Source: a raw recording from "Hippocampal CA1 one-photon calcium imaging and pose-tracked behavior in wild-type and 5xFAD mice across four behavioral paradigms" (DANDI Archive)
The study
One recording of many (201 sessions, 47 mice), collected to ask how CA1 cells represent place, movement, objects and context across days, genotypes (wild type, 5xFAD Alzheimer's model) and treatments (saline, NMDA-receptor blocker MK-801).

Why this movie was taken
It is the memory test of a contextual fear task. Mouse F08, a male 5xFAD aged 11 months, explored the chamber, got a footshock there a week later followed by MK-801 (0.3 mg/kg i.p.), and was returned 7 days after that; no shock or injection today. A head-mounted miniscope images dorsal CA1 through a GRIN lens; GCaMP6s brightens as calcium rises. Left: fluorescence, fixed contrast. Right: local rise above each pixel's 30th percentile, diffuse background removed, black 0 to white +19%; field-wide changes show only on the left. Pixels 2.5 µm; 178 frames over 59.43 s, each averaging 10 raw frames (about 0.34 s), so fast events are blurred; rigid motion correction; no bleaching correction. The clip starts 172 s into the session. The animal is not shown; authors' scoring: repeated freezing bouts from 0.9 to 42.1 s (longest 14.3-20.6 and 22.9-29.9 s), none of 1 s or more afterwards; body motion index mostly 20-70 until 40 s, about 100-480 from 42 s.

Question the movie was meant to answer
Which CA1 cells change their calcium signal, when and where, and does this relate to freezing or movement?

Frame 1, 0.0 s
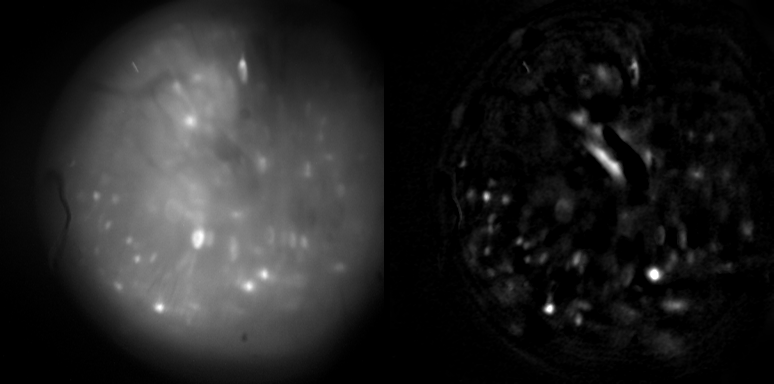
Under the lens lies dorsal CA1, where densely packed pyramidal cells combine CA3 and entorhinal input and fire sparsely, so that each place or context recruits only a small subset. Spiking opens voltage-gated calcium channels; GCaMP6s reports the calcium rise and fades over a second or so. Local interneurons restrain firing, and because the indicator's promoter is not selective, some labelled cells may be interneurons. This aged 5xFAD mouse is back where it was shocked, and the test is whether CA1 activity differs between freezing and moving. With one mouse and no comparison here, effects of amyloid or of earlier MK-801 cannot be separated.

The movie opens just before the first scored freeze, with activity already sparse. One round soma in the lower field and another near the lower left margin stand well above their own baselines, while small cells toward the left rim are modestly raised. The brightest soma in the raw view is not elevated, so its brightness is a steady high baseline, perhaps strong expression, rather than a current transient. Paired bright and dark bands flank a dark streak in the upper centre, and fainter pairs flank round shadows elsewhere. Such pairs mark shadows lying off their usual place, not neuronal firing.

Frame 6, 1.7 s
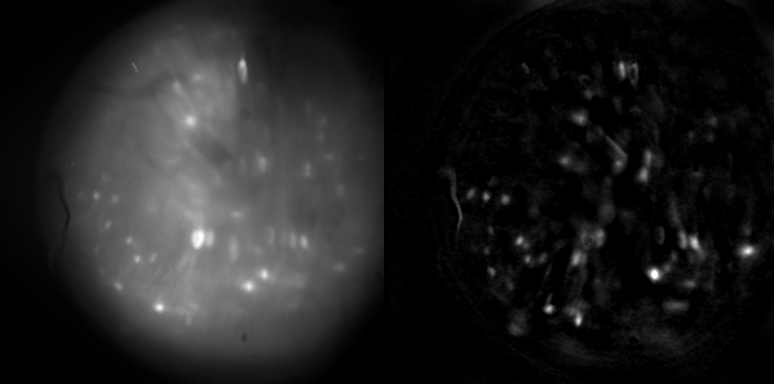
As the mouse enters its first scored freeze at 0.9 s, CA1 keeps firing sparsely, and the active cells turn over rather than falling silent together. The soma near the lower left margin dims steadily, as GCaMP6s does once a burst ends. A neighbour beside it rises abruptly by 0.3 s, before the freeze, then fades slowly. The lower-field soma stays high, suggesting continued spiking or slow calcium clearance. By 1.7 s, well into immobility, the outermost cell at the right margin and another farther inside it have newly brightened within a frame of each other. The onsets across the field are otherwise staggered, which suggests separately recruited cells, but one freeze onset cannot show that freezing drives them.

The paired bands disappear within one frame as the dark streak jumps back by about 20 µm, while somata close to it hold still to within about a micrometre. The tissue has therefore not moved, and the streak is probably an out-of-focus shadow in the light path. The elongated signal that rises beside it around 1.0 s does so after the streak has settled, so it can be read as calcium, as can the signal in the upper field.

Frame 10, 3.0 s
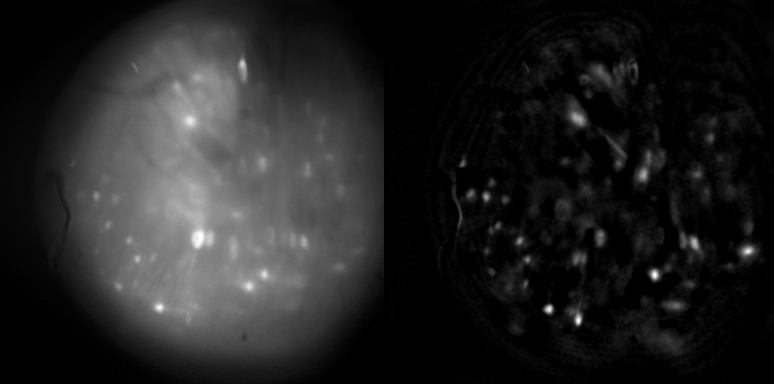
CA1 keeps a largely stable active set rather than recruiting a new ensemble as the mouse pauses between its first two freezes (0.9-2.0 and 3.2-4.4 s). The lower-field soma and the outermost cell at the right margin stay well above baseline for another 1.3 s, each easing only slightly. This fits tapering or renewed spiking stretched out by slow GCaMP6s decay. The soma near the lower left margin brightens again around 2.0-2.4 s, then falls by 3.0 s, probably a second short burst; its neighbour stays raised.

The clearest newcomer is a cell left of the dark streak in the upper field, which climbs over about a second, as calcium would build up over several spikes. Its timing relative to the other cells gives no sign of a synchronous population event. The streak itself holds still throughout, so its jumps cannot have produced this rise.

At 3.0 s a diffuse patch switches on above this cell. It has no cell-like outline, so calcium in neuropil or in cells below the focal plane could cause it; a slight change of focus is the main alternative.

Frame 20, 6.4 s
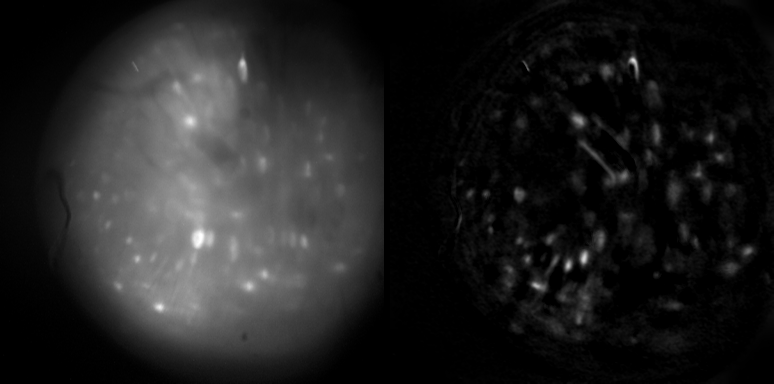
The small active set of CA1 cells is turning over while body motion stays low. The lower-field soma fades gradually, is faint by 4.7 s and is near its baseline at 6.4 s, as expected when spiking stops and calcium clears. The soma near the lower left margin falls away too, its neighbour dims more slowly, and the cells at the right that lit up at 1.7 s decay through the second freeze. A cell beside the steady bright soma peaks near 5.4 s and declines by 6.4 s. These staggered rises and falls fit separate bursts rather than a population event, and do not establish a freezing response.

A pale neighbour of the inner right cell also swells and fades around 4.7-5.4 s, but the diffuse fluorescence of the whole field swells at the same moment, so this rise may be shared background rather than that cell's own spikes.

By 6.4 s several slanted signals stand out in the lower left, probably cells or processes becoming active together. The bands beside the dark streak return from 5.0 s as it shifts partway, but cells elsewhere hold their places. The diffuse upper patch persists to about 4.7 s, so neuropil calcium remains plausible.

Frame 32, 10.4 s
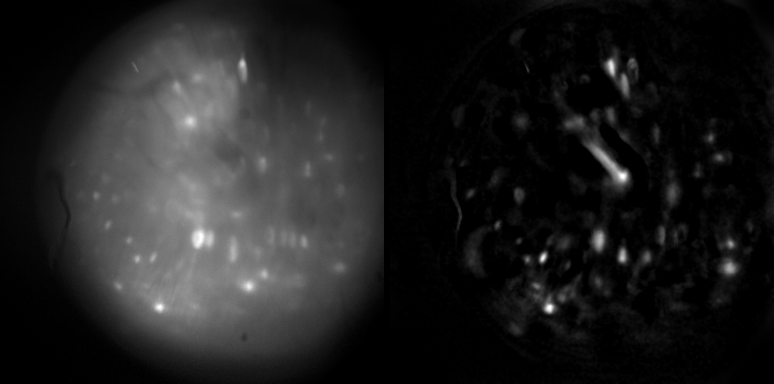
CA1 stays sparsely active, with firing passing to different cells as the slanted lower-left signals fade over about 2 s. The soma near the lower left margin, silent at 8.1 s and stirring by 8.7 s, is far above baseline by 9.1 s, with short processes leading away from it. This probably reflects a burst whose spikes also drove calcium into its proximal dendrites. The processes fade by 10.4 s while the soma stays raised; thin dendrites generally clear calcium faster. A small cell farther inward peaks around 9.7-10.4 s, and the cell beside the steady bright soma and one inside the right margin are strong at 10.4 s. These staggered onsets still argue against a population burst. The lower-left burst starts inside the freeze scored from 7.6 to 9.3 s, so firing does not wait for movement.

The strongest signal is not neuronal: at 9.7 s the dark streak jumps sideways by about 20 µm, uncovering tissue along one edge and covering it along the other. Somata beside it do not move and its width is unchanged, which excludes tissue displacement and a vessel calibre change. Faint round shadows far away shift in the same frame, so the cause probably lies in the light path.

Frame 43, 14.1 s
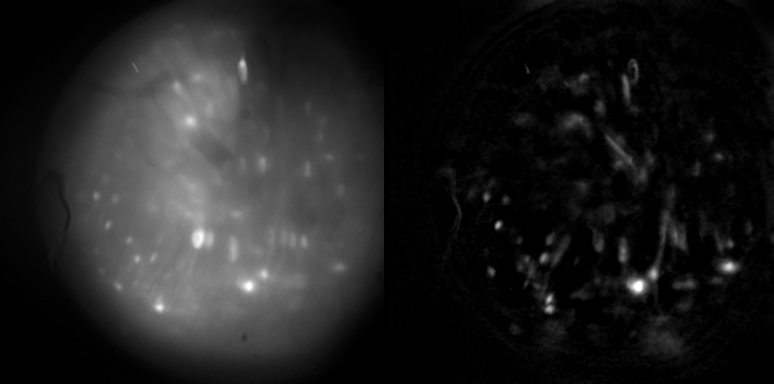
CA1 brings a larger lower-field soma into play, close beside the smaller one that was bright at the start of the movie. The larger soma is modestly raised from 10.7 s and dips by 12.8 s, then jumps by 13.4 s and is the strongest cell at 14.1 s. The smaller soma fires again in the same frames, and a long process joined to it lights up. The process is probably its dendrite, invaded by back-propagating spikes, although the larger neighbour cannot be excluded as the owner. The cell inside the right margin surges slightly earlier, by 12.8 s, and a left-rim cell brightens too. Meanwhile the soma near the lower left margin and the cell beside the steady bright soma fade.

The paired lower-field burst falls inside the short freeze scored from 12.9 to 14.0 s, so it needs no movement. It also precedes the freeze that starts at 14.3 s, so that bout cannot have triggered it.

The dark streak snaps back at 11.4 s and stays put afterwards. It lies far from these cells, so neither lower-field rise depends on it.

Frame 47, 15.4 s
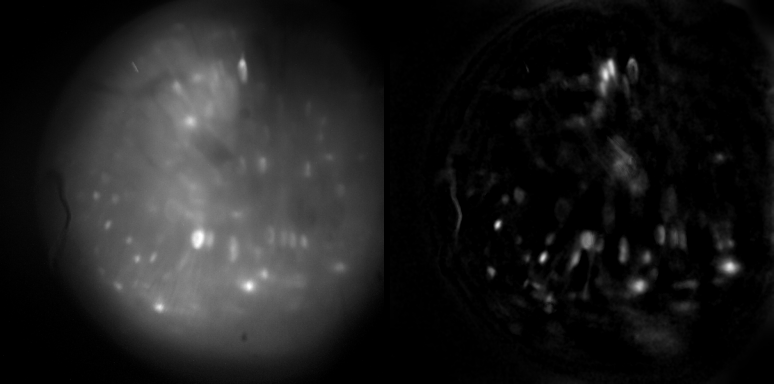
As one of the two longest freezes begins at 14.3 s, only 0.3 s after the previous one ended, CA1 passes activity to another cell rather than falling silent. A soma in the upper field, just left of the bright elongated one, switches on at 14.4 s, peaks at 14.8-15.1 s and then dims over about 2 s, the time course of a short burst. Its onset falls within a frame of the freeze, but one coincidence cannot show a link. By 15.4 s the signal has split and lengthened; the dark streak has not moved, so a neighbouring cell is a likelier contributor than a shift.

The larger lower-field soma decays steadily after its burst. The process beside it loses its signal sooner, consistent with faster dendritic clearance. The cell inside the right margin stays raised through the freeze onset, while a small lower-left cell peaks near 15.1 s.

At 15.4 s the brightest soma itself rises, with thin processes fanning from it, so its high baseline does not mean it is silent. The rise fills the cell body, favouring calcium entry over sideways displacement, but a focus shift remains possible from one frame.

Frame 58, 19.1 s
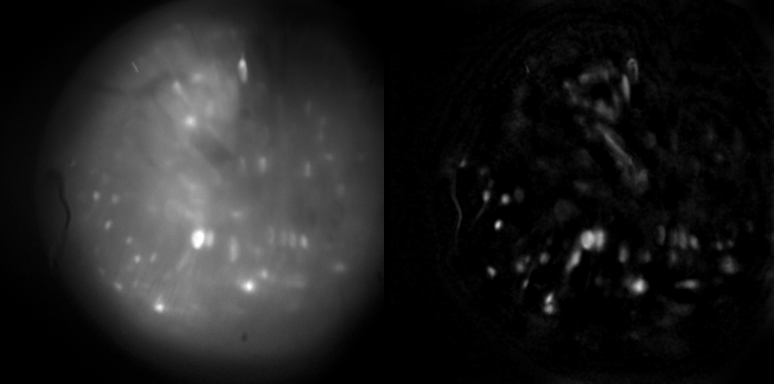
CA1 keeps passing activity between cells while the mouse stays immobile throughout, so freezing here is not a silent state. The soma near the lower left margin bursts by 16.1 s with bright processes, which largely fade within about a second while the soma dims more slowly, repeating the earlier pattern of somatic and dendritic calcium. The larger lower-field soma rises again at 16.8 s, then decays. At 17.5 s the cell beside the brightest soma jumps. That soma strengthens at 17.8-18.5 s as its neighbour eases, so the two are probably separate cells with overlapping activity, although scattered light may mix their signals. The cell inside the right margin decays through the freeze.

The brightest soma's sustained rise makes a one-frame focus shift unlikely. The processes I assigned to it at 15.4 s may partly belong to the lower-left soma, since they peak with its burst.

The elongated upper-field signal comes and goes about every 2 s, in step with a weak brightening and dimming of the whole field, so it probably follows shared background more than its own spikes.

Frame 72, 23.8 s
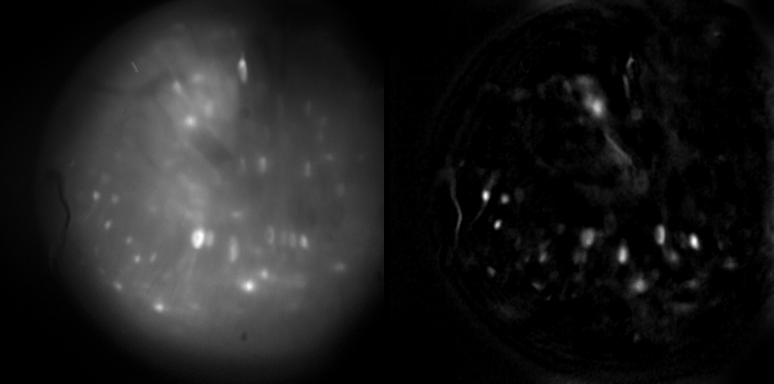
CA1 keeps relaying activity between cells across three freezes separated by pauses of less than half a second (14.3-20.6, 20.9-22.5 and from 22.9 s), with no collective switch at any boundary. The cell inside the right margin bursts by 20.1 s, while the mouse is still immobile, then decays over about 3 s. The cell next inward climbs and peaks around 22.2 s, when a cell to the right of the brightest soma also jumps; both stay raised into the next freeze. Another cell between them lights up only at 23.8 s. The brightest soma and its neighbour ease gradually, and the lower-left soma and processes fade, as calcium clears.

Beneath these bursts the diffuse fluorescence of nearly the whole field swells and ebbs by about 3% either way, roughly every 2 s. Neuropil activity, blood volume or breathing could each produce it, and single cells do not follow it closely in the lower field.

The dark streak shifts partway from 20.5 to 22.2 s, mostly during a scored freeze, so visible movement is not needed for it. The soma just above it is brightest at 23.8 s, after the streak settles, making that rise a credible calcium event.

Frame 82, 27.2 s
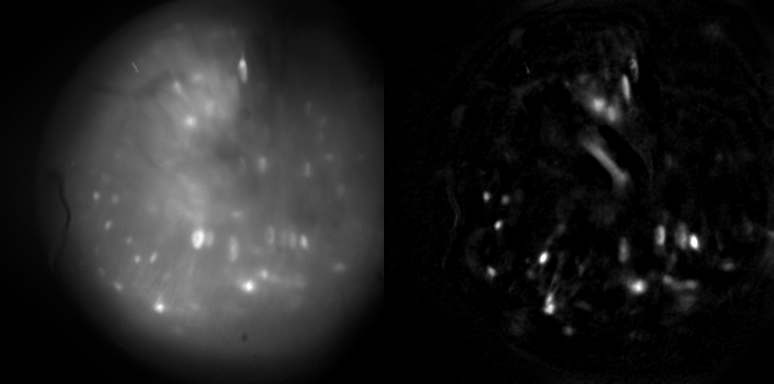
CA1 keeps recruiting bursts midway through the freeze scored from 22.9 s, so sustained immobility again accompanies active, staggered firing. The larger lower-field soma climbs by 24.8 s and stays high for about 2 s before easing. The branching process beside it brightens from 25.5 s, probably as spikes drive calcium into dendrites, though ownership remains uncertain. A small lower-left cell bursts by 26.2 s, followed by the soma near the lower left margin, whose processes peak at 26.5-26.9 s. The processes dim by 27.2 s while that soma stays bright, repeating its somatic and dendritic pattern. Meanwhile the brightest soma returns toward baseline and its right-hand neighbour fades, consistent with calcium clearance after firing ends.

The dark streak jumps sideways again at 27.2 s, well inside the freeze, so it does not require the mouse to move about. Cells next to it stay in place while the streak shifts by about 20 µm, and distant round shadows move with it, so the change is in overlying shadows rather than in the tissue or a vessel. Signals directly along the streak are insecure, but other upper-field rises are not explained by it.

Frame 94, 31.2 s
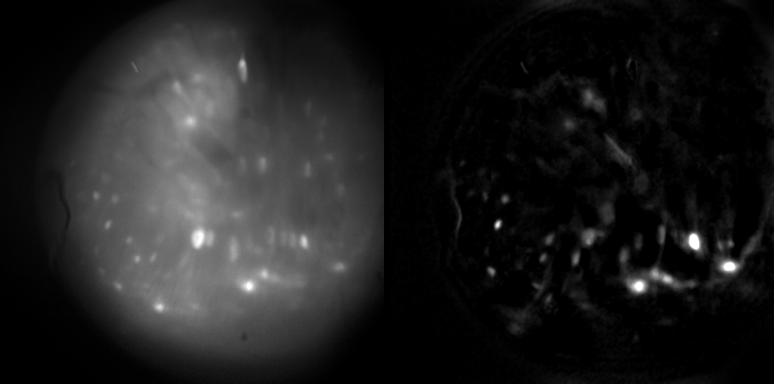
CA1 keeps firing through the end of the long freeze at 29.9 s, and after the mouse freezes again at 30.4 s two cells at the right surge together. The brightest soma rises by 27.9 s with processes below it, and its neighbour is also raised by 28.5 s. Both outlast the return of the dark streak between those times, which favours calcium entry. The outermost right cell is modestly raised at 27.9 s as well. The soma near the lower left margin and the small cell near it fade as calcium clears.

Both lower-field somata dip, then jump with the branching process at 29.5 s, just before the freeze ends; the larger one strengthens again at 30.9-31.2 s. At 30.9 s the cell inside the right margin and the one next inward surge within the same 0.34 s frame, with faint processes around them, probably dendrites filled by strong bursts. This overlap is the closest yet to coordinated recruitment, perhaps through shared input, but chance remains possible. It comes half a second into renewed freezing, so movement is not an obvious trigger.

A thin strand now links the branching process to a cell above, one possible owner beside the smaller lower-field soma on which it sits.

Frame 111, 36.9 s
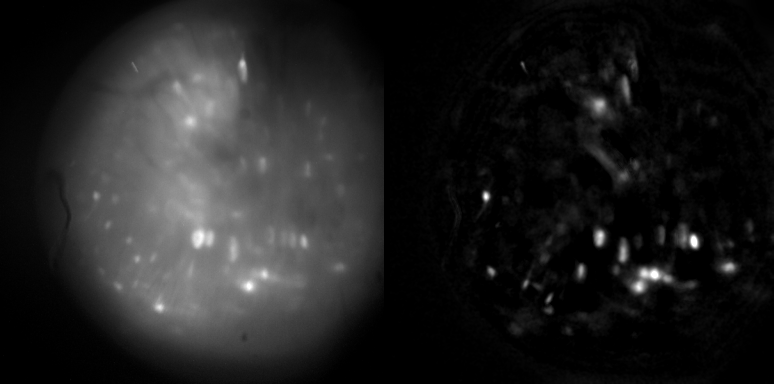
CA1 lets the near-coincident bursts at the right side run down while other cells fire in turn, so that overlap did not grow into a population event. The cell inside the right margin stays bright to about 34.9 s and is dimmer by 36.9 s; its process fades sooner, as dendritic calcium often does. The cell next inward remains high, through renewed spiking or slow decay that the display ceiling partly hides.

The upper-field soma that fired at 14.8 s bursts again, switching on at 32.6 s and fading over about 2 s; the first burst began as a freeze did, this one falls in the middle of a freeze, so it is not tied to freeze onset. Slanted lower-left processes flare around 32.2-33.2 s. The cell right of the brightest soma climbs by 33.6 s and stays raised. A left-rim cell jumps by 35.6 s with a short process, and the brightest soma's neighbour rises by 36.3 s. Most of this happens during freezing (30.4-35.0 and 35.6-36.6 s).

At 36.3 s the smaller lower-field soma on the branching process, bright at the start of the movie, fires strongly and outshines its larger neighbour, making it the likelier owner of the process.

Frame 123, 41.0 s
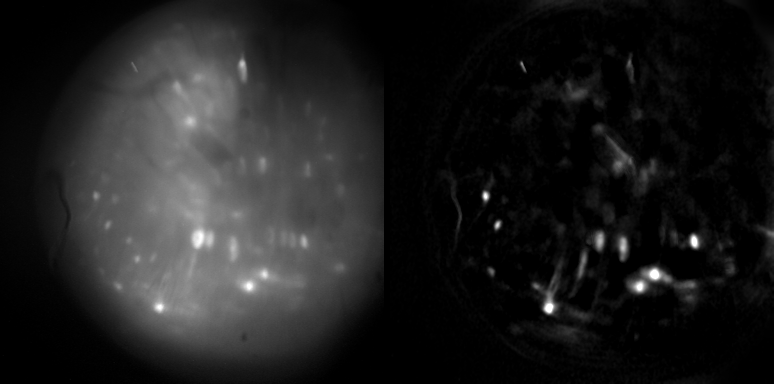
CA1 keeps several cells active while one falls quiet and another bursts, through two more freezes (37.6-38.9 and 39.2-42.1 s). The cell next inward from the right margin stays high, as does the smaller lower-field soma on the branching process. Its larger neighbour strengthens again from 39.6 s, probably through renewed spiking, while the cell inside the right margin fades as its calcium clears. The left-rim cell dims by 38.9 s, then fires again by 40.3 s, and its neighbour has switched on since 38.3 s.

The soma near the lower left margin, silent at 40.3 s, jumps at 40.6 s and peaks by 41.0 s with long processes running inward, probably dendrites invaded by its spikes. The brightest soma is only weakly raised then, so these processes more likely belong to the lower-left cell. This burst precedes the last freeze's end at 42.1 s, so that transition cannot have triggered it.

The dark streak stands displaced from 37.3 to 38.6 s and snaps back at 38.9 s. Cells hold still meanwhile and remote round shadows move with it, so neither the tissue nor a single vessel explains it.

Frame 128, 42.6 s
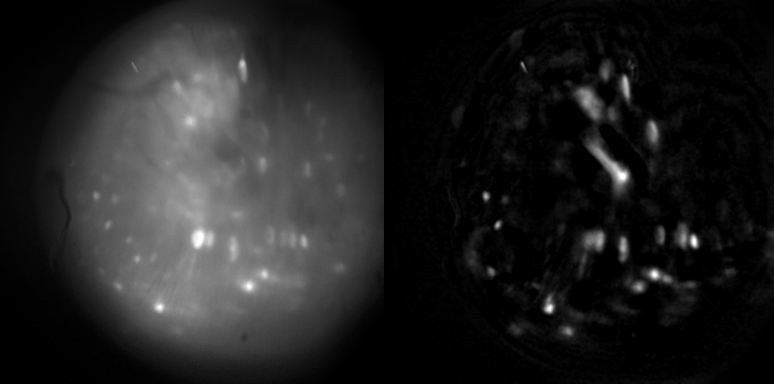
CA1 changes state as the last freeze ends at 42.1 s: the diffuse fluorescence of the whole field starts to climb, about 7% between 42.0 and 42.6 s. Neuropil and out-of-focus cells excited as the animal arouses could cause it; in cortex, blood-flow changes at locomotion onset also alter apparent fluorescence (PMC12119086). Local recruitment begins slightly earlier and is staggered. A diffuse upper-field patch grows from 41.6 s, and an elongated cell beyond the dark streak switches on at 42.0 s, within a frame of the freeze's end. The long upper-field soma and a small cell beneath the lower-left soma strengthen by 42.3 s. Shared input around the transition is possible, but one transition cannot establish it.

Earlier bursts are running down: the lower-left soma dims more slowly than its processes, as before, while both lower-field somata decline as calcium clears.

At 42.6 s the dark streak jumps sideways with the distant round shadows, just as body motion rises. The cells do not jump with it, so the brightest soma's rise around this time and the upper-field signals away from the streak can stand as calcium.

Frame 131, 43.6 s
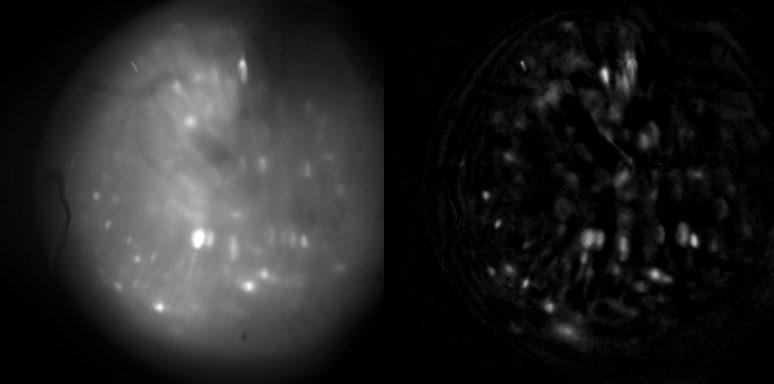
CA1 is lifted as a whole into the first 1.5 s of movement: diffuse fluorescence is about 16% higher at 43.6 s than at 42.0 s, in every part of the field. The local view removes this shared rise, so it shows only which cells stand out from it. Population and neuropil calcium may be increasing with movement, but blood volume or focus could contribute, and the recording cannot separate them. Many faint patches emerge together at 43.6 s, as weak cells would if they followed the same drive or the same background.

The brightest soma and its neighbour stay above baseline after the dark streak snaps back, so their rise is probably genuine calcium. The cell next inward from the right margin declines slowly, the lower-left soma keeps dimming, and the larger lower-field soma loses about half its signal by 43.0 s.

The upper-field soma left of the long one bursts again, climbing to its peak at 43.3 s. The streak jumped just before, but this cell does not move, and it has fired in the same way during freezing, so it is credible and not selective for movement. The cell beyond the streak fades by 43.6 s.

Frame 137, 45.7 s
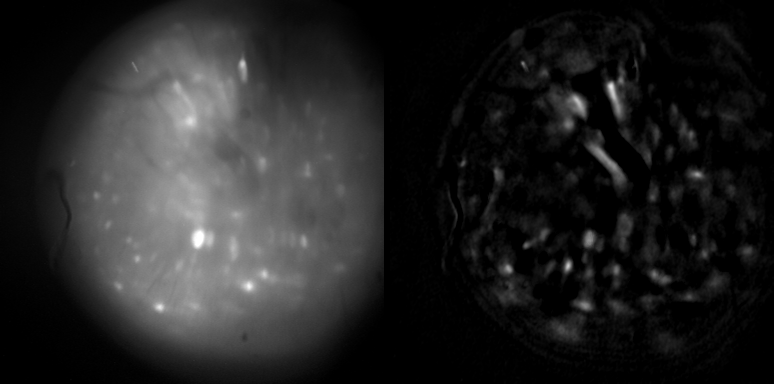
CA1 loses much of its earlier lower-field activity as movement continues, while the field's diffuse fluorescence stays about 16% above its level at the end of freezing. The lower-left soma, both lower-field somata and the brightest soma's neighbour ease over about 2 s, as calcium clears when firing stops; the brightest soma itself stays raised. The cell next inward from the right margin declines smoothly from 43.0 to 45.7 s, at a pace GCaMP6s could follow, whereas its pale neighbour drops out at 44.3 s. That part of the tissue also shifts by a micrometre or two, which could exaggerate the loss.

New activity appears in the upper field. A soma left of the dark streak jumps in one frame at 44.7 s, with a process that also brightens in the raw view, and then starts to decay, as after a burst; a cell beside it follows at 45.7 s. An elongated cell near the streak's upper end rises at 44.3-44.7 s and fades slowly. A steady bright soma close by does not move, so these are likely calcium events. Only the bar beside the streak, displaced from 45.0 s, is uncovered tissue rather than a dendrite.

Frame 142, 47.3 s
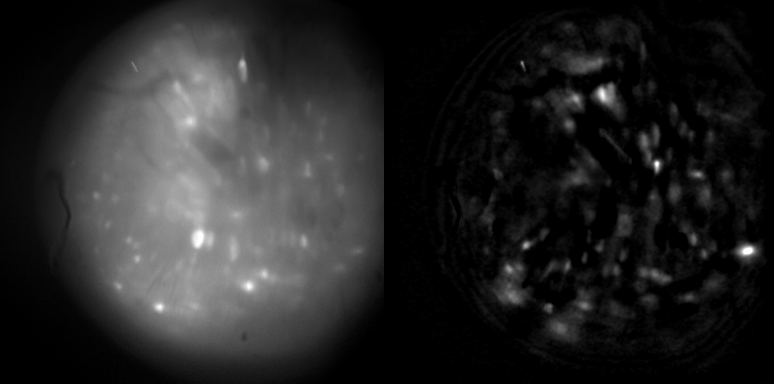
CA1 produces its clearest single-cell burst since the mouse began moving. The outermost cell at the right margin brightens by 46.0 s and climbs over about 1.3 s, as calcium accumulates under repeated spiking. It holds its position and shape and starts before the dark streak shifts back, so displacement is an unlikely cause. It lies at the same place as the cell that switched on at 1.7 s during the first freeze, and again weakly at 27.9 s, so its firing is not exclusive to movement.

The bar beside the streak fades between 46.0 and 46.7 s as the shadow returns, supporting uncovered tissue rather than a dendrite. A compact spot beyond the streak's lower end and a broader signal near its upper end both jump at 47.0 s, after the streak has settled. The compact spot triples within one frame, which fits a brief burst, although brightening shared with its surroundings may add to it.

The brightest soma returns to near its baseline, consistent with calcium clearance, while the lower-left signal spreads diffusely. Neuropil activity or defocus could explain that spread.

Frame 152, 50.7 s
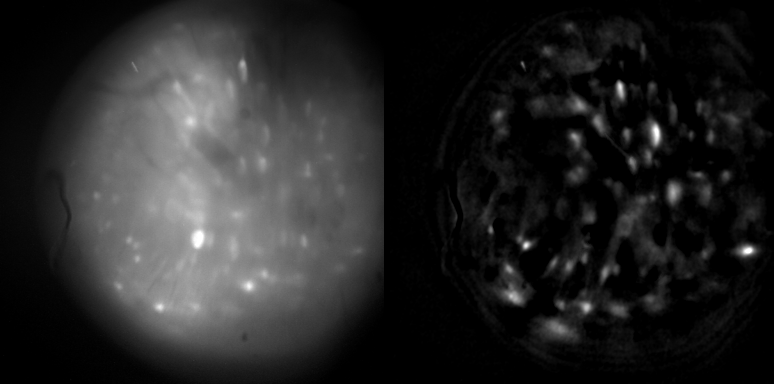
CA1 recruits a cluster of neighbouring cells beyond the dark streak as the mouse keeps moving, with staggered rather than simultaneous bursts. One elongated cell brightens by 48.0-48.3 s and fades from 49.0 s, while the cell beside it, which switched on briefly as freezing ended, climbs and peaks around 49.4-50.0 s. They hold separate positions, which favours successive firing over one cell sliding sideways. A rounder cell farther from the streak rises by 49.0-49.7 s and stays up. By 49.4 s a compact soma near the streak's upper end emerges from a broad patch, then eases. Several of these cells also stand out in the raw view. Place- or movement-related input could recruit them, but without the mouse's position this is a guess, and the brighter background during movement may lift the slower rises.

The outermost right cell dims slightly by 49.0 s, then recovers in the same place, probably with renewed spiking. The compact spot beyond the streak's lower end has fallen by half within about a second of its peak, which fits GCaMP6s decaying after a short burst. The streak itself holds still through this stretch, so it does not produce these signals.

